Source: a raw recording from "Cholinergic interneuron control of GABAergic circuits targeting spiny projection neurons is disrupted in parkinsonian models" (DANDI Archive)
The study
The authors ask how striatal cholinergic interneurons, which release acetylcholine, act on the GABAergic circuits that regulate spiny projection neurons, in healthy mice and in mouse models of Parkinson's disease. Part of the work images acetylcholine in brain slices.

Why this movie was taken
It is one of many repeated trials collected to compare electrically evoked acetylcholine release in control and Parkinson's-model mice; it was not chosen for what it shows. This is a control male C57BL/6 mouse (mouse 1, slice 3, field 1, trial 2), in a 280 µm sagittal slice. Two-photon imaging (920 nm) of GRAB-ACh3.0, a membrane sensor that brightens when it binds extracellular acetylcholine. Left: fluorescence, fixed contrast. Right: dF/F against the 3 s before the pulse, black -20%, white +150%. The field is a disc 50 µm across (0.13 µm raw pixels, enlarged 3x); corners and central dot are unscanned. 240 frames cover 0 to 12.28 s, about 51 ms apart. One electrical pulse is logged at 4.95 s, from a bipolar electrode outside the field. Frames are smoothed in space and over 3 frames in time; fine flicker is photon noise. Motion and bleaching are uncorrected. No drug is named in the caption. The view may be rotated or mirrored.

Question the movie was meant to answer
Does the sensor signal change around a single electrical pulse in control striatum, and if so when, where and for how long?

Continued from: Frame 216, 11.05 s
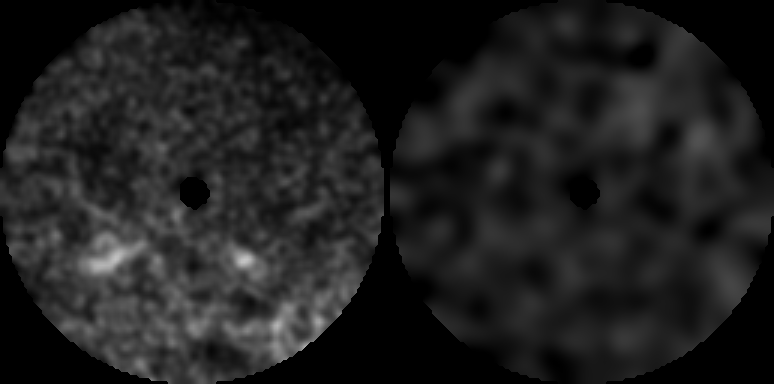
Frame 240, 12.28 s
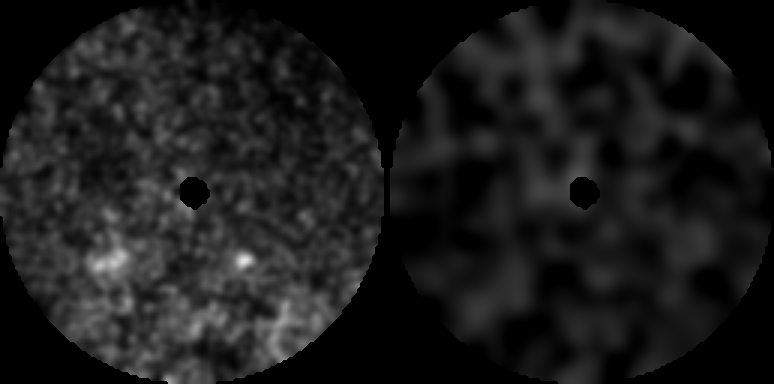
The neuropil shows no second release from about 6.1 to 7.3 s after the pulse, but its average sinks slightly, to about 4-5% below baseline by the end. All quarters of the field fall together and slowly. Slow bleaching explains this most simply, since other control fields drift down by a similar few percent; reduced tonic acetylcholine would look alike and cannot be excluded. Patches brighten briefly at 11.25 s near the sensor-poor rim and at 11.87 s beside the large hollow, but each is gone about 200 ms later, so neither is a convincing spontaneous release. The stronger mottling at 12.28 s probably reflects less temporal averaging at the end of the recording, not patchy cholinergic activity.

Across the trial, the axons produced one resolvable field-wide acetylcholine response. It began within about a frame of the pulse, peaked by about 90 ms at roughly 74% above baseline, lost half its signal over the next 200 ms and was near rest by 1-1.5 s. This fits synchronous release followed by clearance, through diffusion and acetylcholinesterase, and by sensor unbinding, but without drugs one trial cannot separate those steps or tell direct axon firing from recruited interneurons.

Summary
Cholinergic interneurons supply this striatal neuropil through dense axons. Diffusion and acetylcholinesterase limit how long their transmitter lasts, and GRAB-ACh3.0 reports the occupancy that results. From 0 to about 4.8 s the tissue showed no field-wide release; its average settled from about 5% above baseline to zero, probably early bleaching, and one thin process stood 20-30% above the field at about 0.3-0.7 s. At 4.88 s the sensor began to brighten, probably because smoothing pulled the response to the 4.95 s pulse slightly backwards. By 4.98 s nearly the whole field had joined, and at 5.04 s it peaked at about 74% above baseline on average. So many varicosities probably released together.

Decline was under way across the field at 5.09 s. Occupancy had halved by 5.24 s, averaged about 9% above baseline by 5.65 s and was near rest by about 6.1-6.4 s. No second field-wide release followed; the average wandered up to about 7% near 8.5 s and ended 4-5% below baseline, which focus drift and bleaching could explain. The likely sequence is brief synchronous release, clearance of free acetylcholine and sensor unbinding, but this trial cannot separate those steps.

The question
Yes: the sensor signal rises around the single pulse. Onset falls within about one frame of 4.95 s (4.88-4.93 s), the peak comes at 5.04 s, half the signal is lost over the next 200 ms (time constant about 0.25 s), and most neuropil is near baseline 1-1.5 s after the pulse. The rise covers almost the whole 50 µm field. The centre leads the rim at onset, as in control fields from other mice, so that order comes from scanning. At the peak the response is uneven, weakest beside the large dark hollow and strongest over one small process.

The movie answers when, broadly where and how long clearly for this trial. It answers only partly at finer scale: smoothing blurs onset, and photon noise prevents mapping release sites. One trial cannot show reproducibility, the release mechanism or any difference from Parkinson's-model mice.

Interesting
1. Neuropil beside the large dark hollow responds at about half the field average, although the membrane there has ordinary sensor brightness; a patch over very bright membrane near the sensor-rich rim is also weak. Few varicosities nearby, or sensor that acetylcholine cannot reach, could explain them. I am fairly confident of the weak responses, not their cause. Averaging trials, saturating the sensor with acetylcholine and staining for the vesicular acetylcholine transporter would help.

2. One small process nearly triples in fluorescence at the peak, rebounds at 5.40-5.50 s while the field falls, and brightens again near 10 s as it did at 0.3-0.7 s. Local release from a few varicosities is possible, but a slight focus shift of a thin bright process would look similar. Confidence is moderate that the site recurs, low about why. A reference dye for focus, and trials with a sodium-channel blocker or a muscarinic antagonist, would test it. The largest deposit, by contrast, rises with the field, so at least part of its sensor is accessible.

3. No dip directly follows the response. Cholinergic interneurons can pause for about 0.6 s after one evoked spike (PMC12187130), which would be hidden beneath the sensor's decay, so this trial says little about a pause. Cell-attached recording during imaging, plus the antagonist to reveal tonic occupancy, would test it.

